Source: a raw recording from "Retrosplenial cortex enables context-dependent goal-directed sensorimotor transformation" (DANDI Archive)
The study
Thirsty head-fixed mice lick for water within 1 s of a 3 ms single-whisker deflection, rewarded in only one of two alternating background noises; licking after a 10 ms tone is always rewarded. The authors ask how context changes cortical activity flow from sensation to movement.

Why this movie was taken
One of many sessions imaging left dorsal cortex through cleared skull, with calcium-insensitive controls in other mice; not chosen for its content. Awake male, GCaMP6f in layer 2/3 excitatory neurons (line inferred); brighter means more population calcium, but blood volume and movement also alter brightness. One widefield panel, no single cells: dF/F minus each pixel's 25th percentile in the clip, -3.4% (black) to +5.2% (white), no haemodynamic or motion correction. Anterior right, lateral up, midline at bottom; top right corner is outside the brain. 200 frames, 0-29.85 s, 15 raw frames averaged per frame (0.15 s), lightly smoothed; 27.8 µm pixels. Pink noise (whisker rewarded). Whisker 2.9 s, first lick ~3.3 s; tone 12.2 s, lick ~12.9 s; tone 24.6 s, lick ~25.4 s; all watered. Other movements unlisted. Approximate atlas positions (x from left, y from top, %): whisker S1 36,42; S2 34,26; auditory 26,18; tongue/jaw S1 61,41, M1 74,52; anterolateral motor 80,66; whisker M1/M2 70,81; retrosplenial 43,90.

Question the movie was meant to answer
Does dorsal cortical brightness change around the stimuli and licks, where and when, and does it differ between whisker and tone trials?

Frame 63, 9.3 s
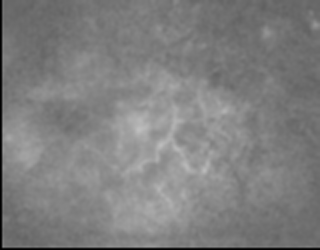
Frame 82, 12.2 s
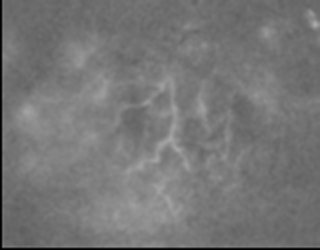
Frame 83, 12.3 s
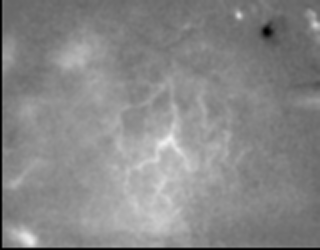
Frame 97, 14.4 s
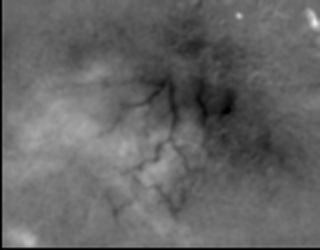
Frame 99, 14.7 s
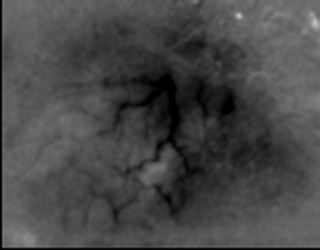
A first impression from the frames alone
A stable, round dim patch returns about 4 to 6 s after each strong event. Seen: the same rounded patch is darker than its surround at 8.4 s, 17.9 to 19.5 s, 24.6 s and 29.9 s, ringed by bright arteries. These times fall about 4 to 6 s after the three licks and the unlisted bursts. It is a different patch from the late-dim tissue inside the fork at 17.0 s. It also adjoins the tissue that saturates at 20.0 and 24.9 s. Inference: it may be a local area of prolonged neuronal suppression after a burst, or a microvascular or venous compartment that empties late. Its fixed outline and persistence of more than 1.5 s favour an anatomical unit. The notes describe lag only within the fork.

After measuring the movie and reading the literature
Round dim cortical patch between activity bursts
In one 30-second recording from one mouse, a round spot of cortex about 0.8 mm wide looked darker than its surroundings in four separate quiet spells, but whether this reflects nerve-cell activity or blood could not be tested.

The decisive tests were not possible: there is no blood-correction channel, no body video and only one 30 s clip with three licks. The one repeat test available, a second session of the same mouse aligned by vessels, did not show a regular event-locked patch. None of five other movies repeats it.

What is seen is a round region of somatosensory cortex darker than vessel-masked tissue around it at all four reported times, by 0.40-0.65%, against 0.03-0.17% in five other quiet windows. Its pattern recurs, correlating 0.64-0.89 with the longest episode. Its 0.8 mm outline is clean in two of four windows. Two of 572 grid sites show equally long dimming, and this site was chosen after viewing.

The stated rhythm is only partly right. The pattern becomes strong 4.0-4.5 s after three licks, the last truncated by the clip end, but two other bursts do not fit and a weaker version precedes the first event. The permutation value of 0.03 is post hoc.

The sign of the underlying change is mixed. In two episodes the surround is raised above every quiet window; in the other two the patch itself is below four of five quiet windows. At 17 s the patch falls and the ring rises by similar amounts. Suppression therefore cannot be read from the dim disc.

The patch outshines its ring at four of five bursts, but is relatively dim in the fifth. I favour, at about 45%, a small territory with activity different from its neighbours. It lies between tongue/jaw and forepaw S1 by the supplied atlas and the paper's forepaw rule; body part is unknown.

Blood is a close rival at about 35%. The patch darkens later than its ring after three bursts, and its pattern is already present, at low contrast, while the dip recovers. Against blood, contrast deepens by 0.41 in 0.45 s at 17.1-17.55 s, beyond the typical GFP site's largest step, though GFP extremes were not compared and GFP mice do contain slow dim sites.

Processing: binning to 0.15 s, light smoothing and enlargement do not make a disc that comes and goes. The per-pixel percentile can create a constant offset, not the 0.5% change. Excerpting matters more: 30 s can make a few coincidences look like a rhythm.

The source passages read do not describe it. The nearest opened paper, PMC8285666, reports brief stimulus-locked deactivation of orofacial cortex. What remains new is one local, slow, unexplained dim disc in one clip.

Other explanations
1. Blood, about 35%: local microvascular or venous lag, or uneven recovery of blood volume. For: uncorrected 488 nm signal; patch darkens later than its ring after three bursts; its pattern already correlates 0.5-0.6 at about 16.1-17.0 s, soon after the dip, so the dim phase may be continuous with blood recovery; GFP mice have slow dim sites. Against: contrast is small at 16.2-17.0 s (-0.17) then deepens within 0.45 s; maximum single-frame change at this position in GFP is 0.10 and 0.15. In this movie the maximum is 0.85, but that is a burst onset; the dim onset itself is only about 0.20 per frame.
2. Active, prolonged post-burst neuronal suppression, about 12%. For: in 2 of 4 episodes the patch is below 4 of 5 quiet windows; delay 4.0-4.5 s after three licks. Against: in 8.4-10.2 s the patch is above all five quiet windows; 2 of 5 bursts do not share the delay; second session does not repeat it.
3. Baseline or display artefact, about 8%. Each pixel's 25th percentile sets an arbitrary constant offset, which may explain the usual -0.1 to -0.2. It cannot make contrast change over time by 0.5%.

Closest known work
Nearest opened: PMC8285666, Esmaeili 2021: transient deactivation of tongue/jaw S1 and M1 in widefield images, and of tjM1 firing, after whisker stimulus in expert mice. Same: local signal decrease in orofacial sensorimotor cortex in a licking task. Differs: broad, stimulus-locked within fractions of a second, averaged over many sessions with tdTomato controls. Left as new: only a 0.8 mm disc seconds after licks in one uncorrected clip.
PMC12119086 (opened): haemodynamic occlusion in GFP mice varies across cortex and depends on behaviour; supports the blood rival. No fixed round patch in the passages read.
PMC10097678 (opened): widefield map of forelimb S1 during passive movement; adjacent territory, activation only.
PMC6859494 (opened): widefield map of tongue-jaw S1 and M1; evoked activation.
PMC13313688 (source, opened): not described in passages read.
PMC11785022 (not opened, search excerpt): post-stimulus undershoot of blood volume depends on type-I nNOS neurons.

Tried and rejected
Constant contrast from bright vessels: rejected (masked contrast -0.03 to -0.65). Fixed 4-6 s latency after every strong event: 3 of 5 bursts, one truncated. 'Patch stays at its floor while the surround rises': true in 2 of 4 windows only, so withdrawn as a general statement. 'Patch vanishes between the dip and the dim phase': withdrawn, since the pattern correlation is already 0.5-0.6 then. Count of long dim sites as GCaMP/GFP discriminator: does not separate indicators. Seed blob: weak support only. Burst-onset shape: does not consistently reproduce the patch outline (correlations +0.05 to -0.76).

